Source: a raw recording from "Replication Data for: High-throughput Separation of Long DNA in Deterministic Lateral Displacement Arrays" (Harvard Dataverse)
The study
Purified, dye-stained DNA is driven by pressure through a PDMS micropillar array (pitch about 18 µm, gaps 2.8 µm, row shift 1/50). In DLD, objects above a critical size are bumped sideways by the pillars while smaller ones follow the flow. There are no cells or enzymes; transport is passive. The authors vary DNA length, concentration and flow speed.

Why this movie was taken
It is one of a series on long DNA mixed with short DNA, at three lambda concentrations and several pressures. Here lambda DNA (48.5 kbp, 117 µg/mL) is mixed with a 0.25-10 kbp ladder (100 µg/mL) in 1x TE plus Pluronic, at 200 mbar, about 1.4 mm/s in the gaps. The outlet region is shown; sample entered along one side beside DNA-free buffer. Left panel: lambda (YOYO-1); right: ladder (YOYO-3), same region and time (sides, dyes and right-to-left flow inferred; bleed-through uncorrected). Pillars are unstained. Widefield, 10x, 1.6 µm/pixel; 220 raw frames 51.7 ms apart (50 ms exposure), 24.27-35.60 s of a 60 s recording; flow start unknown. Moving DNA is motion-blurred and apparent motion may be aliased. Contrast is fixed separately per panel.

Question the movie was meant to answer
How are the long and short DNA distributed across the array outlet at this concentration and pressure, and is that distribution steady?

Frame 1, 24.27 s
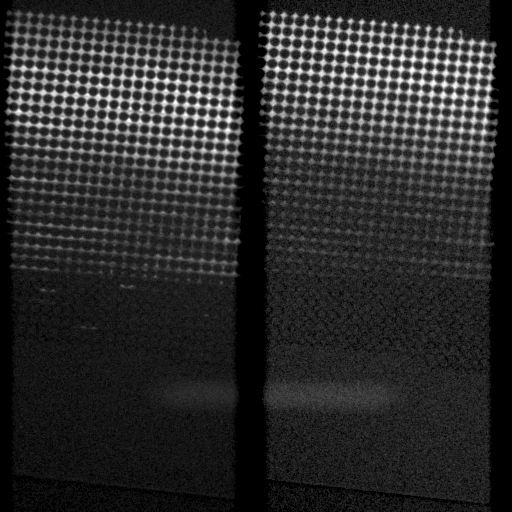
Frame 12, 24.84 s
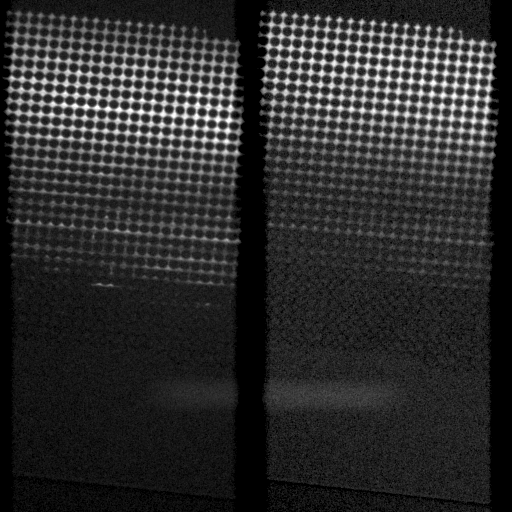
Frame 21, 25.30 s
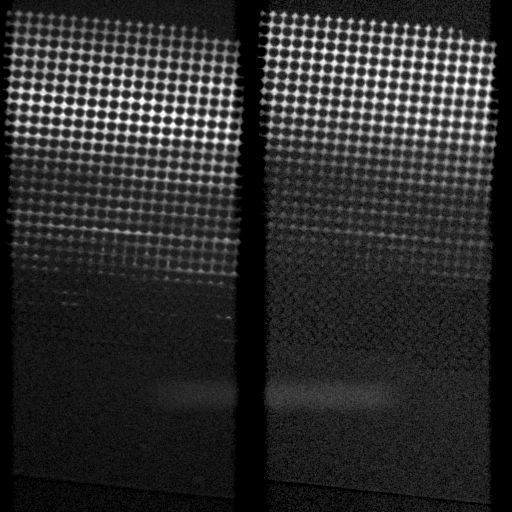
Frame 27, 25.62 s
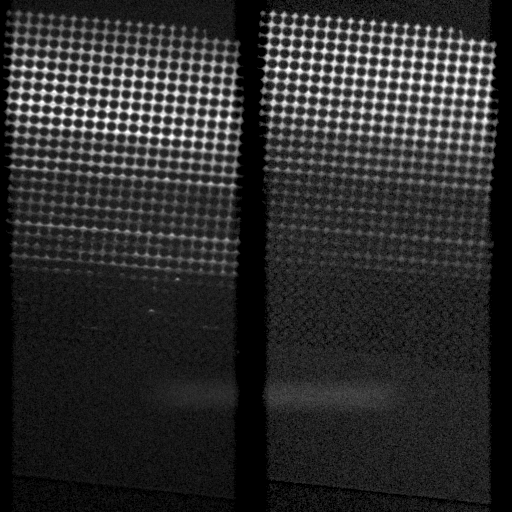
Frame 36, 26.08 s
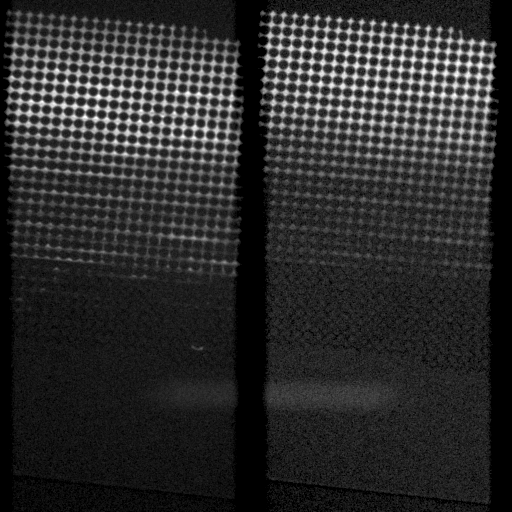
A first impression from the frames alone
Lambda fluctuates strongly in the margin and outer lanes while the wall-side rows stay almost constant. Seen: parcels repeatedly enter upstream, widen the dense lambda band by one or two rows and drain downstream. The wall-side rows stay nearly unchanged in both channels (about 1-2% by the notes). Inference: unevenness in the loaded solution should reach the wall rows too, unless it sits only at the sample/buffer boundary. The noise may therefore arise at that boundary or inside the array, for example from clumps forming and breaking up, intermittent switching between bumping and zigzag paths, or weak elastic fluctuations. The notes favour irregular supply without explaining this restriction. Bright wall rows could still hide small changes if the display or camera is near saturation, mainly in the ladder panel.

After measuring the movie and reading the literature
DNA stream gets lumpier further from the wall
In all five movies of a pillar array that pushes long DNA sideways, the signal near the side wall was the steadiest and became lumpier row by row away from it, though part of the steadiness at the wall may only be light from well-mixed short DNA.

Missing first: no inlet or mid-array movie, dilute run or single-dye control was available, so the cause of what follows is untested.

Long lambda DNA entering this array along one wall is pushed sideways by the pillars, while short ladder DNA mostly stays nearer the wall. The first reader saw steady lambda near the wall and flickering lambda further out. The pixels bear this out in 5 of 5 movies and in both colour panels. In the main movie lambda varies by 3-4% in the two rows next to the wall, 6-10% towards the brightest row, 11-25% on the falling flank and 50-70% at the outer edge. It is a gradient, not a sharp contrast; the quoted 1-2% fits row averages or the ladder.

It is not made by display, noise correction or the choice of excerpt. Among rows of equal mean brightness the outer one fluctuates more in 55 of 57 overlapping pairs from four movies; the gradient is there in each half of every excerpt and without noise correction. An outer-row modulation added to a wall row is recovered in full.

The fluctuations are parcels carried downstream. In the main movie they raise the variance of total lambda above that of independent rows; elsewhere the excess is smaller. Variance relative to mean is lowest at the wall in 5 of 5. Beyond the brightest row it changes little in two movies and keeps rising in three. This fits a sorter that leaves small, numerous units at the wall and moves larger parcels outward, but no parcel was sized.

One caveat was not raised by the first reader. In most wall rows the steady light is richer in ladder than the fluctuating light. If a tenth of the ladder signal reaches the lambda panel, the wall-to-core rise stays in 5 of 5; if three tenths does, by leakage or dye exchange, it is lost or reversed in 3 of 5. The rise towards the outer rows survives in 5 of 5.

The reader argued that uneven loading should reach the wall. Steady ladder there (0.7-1.7% in 4 of 5, 5.1% in the fifth) disfavours gross unevenness, but wall rows hold a different mixture, so boundary supply and in-array grouping stay open.

The nearest paper is the source, which plots time averages for this series, reports unstable displaced T4 streams and suggests 'super-molecules'. Related work describes DNA waves in pillar arrays. Seven searches did not turn up the row-by-row noise gradient. It is a new case of a known kind.

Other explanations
1. Colour effect: ladder light, or YOYO-1 exchanged onto ladder, dilutes lambda fluctuations at the wall. Likely to contribute (about 50%, not exclusive). Lambda minus beta x ladder, three wall rows against three peak rows. beta=0.1: rise kept in 5 of 5. beta=0.3: gone in the main movie (10.2 v 10.2%) and in 230 ug/mL at 500 mbar (10.7 v 11.1%), reversed in 117 ug/mL at 500 mbar (22.2 v 14.0%), kept at 100 mbar (5.0 v 6.7%) and 3000 mbar (7.6 v 26.9%). The outer five rows stay at 28-62% in 5 of 5, so the outward rise does not depend on this. True beta is unknown; upper bounds are 0.37-0.58. Direct YOYO-3 leakage into a YOYO-1 band should be small (general knowledge); exchange is not excluded.

2. Irregular supply at the sample/buffer boundary. Possible (about 30%). Main movie: total lambda varies 4.6% against 2.4% for independent rows; the excess is smaller elsewhere (4.2 v 3.2, 3.5 v 3.0, 2.9 v 1.8, 4.4 v 3.2%). Rows 0 to +7 co-vary clearly only at 200 and 100 mbar. Needs an inlet movie.

3. Irregularity of the whole loaded solution. Disfavoured in 4 of 5 by ladder wall rows at 0.7-1.7%; less so in the movie with 5.1%. Wall rows hold a different mixture, so not decisive.

4. Stream wobble. Disfavoured as the main cause: flank correlations -0.01, -0.10, 0.03, -0.22, 0.08, none beyond the null spread (sd 0.08-0.27). Weak test; rising flank against outer rows gave -0.30 in one movie.

5. Local bump/zigzag switching. Not excluded upstream; in view, excess total variance speaks against it as the sole cause.

6. Elastic waves. Unproven: no common frequency (main per-row peaks 0.09-0.53 Hz, 11 s record). Parcels appear longer at 500 mbar (mostly 250-680 um) than at 200 mbar (about 70-250 um), partly through blur. Growth with speed does not speak for a fixed passive size.

7. Saturation, noise or drift: excluded as the cause.

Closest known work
Nearest: PMC9611613 (source, opened through the record): same device and data. Same: unevenness of the displaced stream at high DNA concentration, suggested transient super-molecules. Differs: reported for T4, as stream undulation and variation along it; no fluctuation by row. Left as new: only the measured row-by-row rise in 5 of 5 lambda+ladder outlet movies.

PMC10893274 (passages read): temporal spectra of DNA concentration fluctuations in square, hexagonal and disordered arrays at 400 ug/mL lambda; waves need about 50 rows to form. No wall-to-outer noise gradient in a sorting array in those passages.

PMC10603618 (passages read): viscoelastic waves and fluctuations around triangular pillars; instability onset estimates at Deborah numbers of about 46-230. Different geometry and question.

PMC13118485 (passages read): DLD routes microspheres and their clusters by size. Supports larger groups going outward; no DNA, no temporal noise.

PMC3799460 (passages read): YOYO equilibrates slowly on DNA, faster with heat or salt. Bears on dye exchange only.

PMC5430809 (seen in search, not opened): flow instabilities of entangled DNA in a rheometer.

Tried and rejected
Saturation, display scale, drift and camera noise as the cause. Low brightness as the whole cause: rejected by equal-brightness rows, 55 of 57 pairs. Lateral wobble: no flank anticorrelation beyond chance. A dominant shared oscillation: none found in 11 s. My own first reading that packet size is level beyond the brightest row: holds at most in 2 of 5 movies, withdrawn as a general claim. Subtraction near maximum beta was not used, since its divergence is arithmetic. Parcel speeds are pattern speeds, may be aliased, and could not be resolved at 3000 mbar.

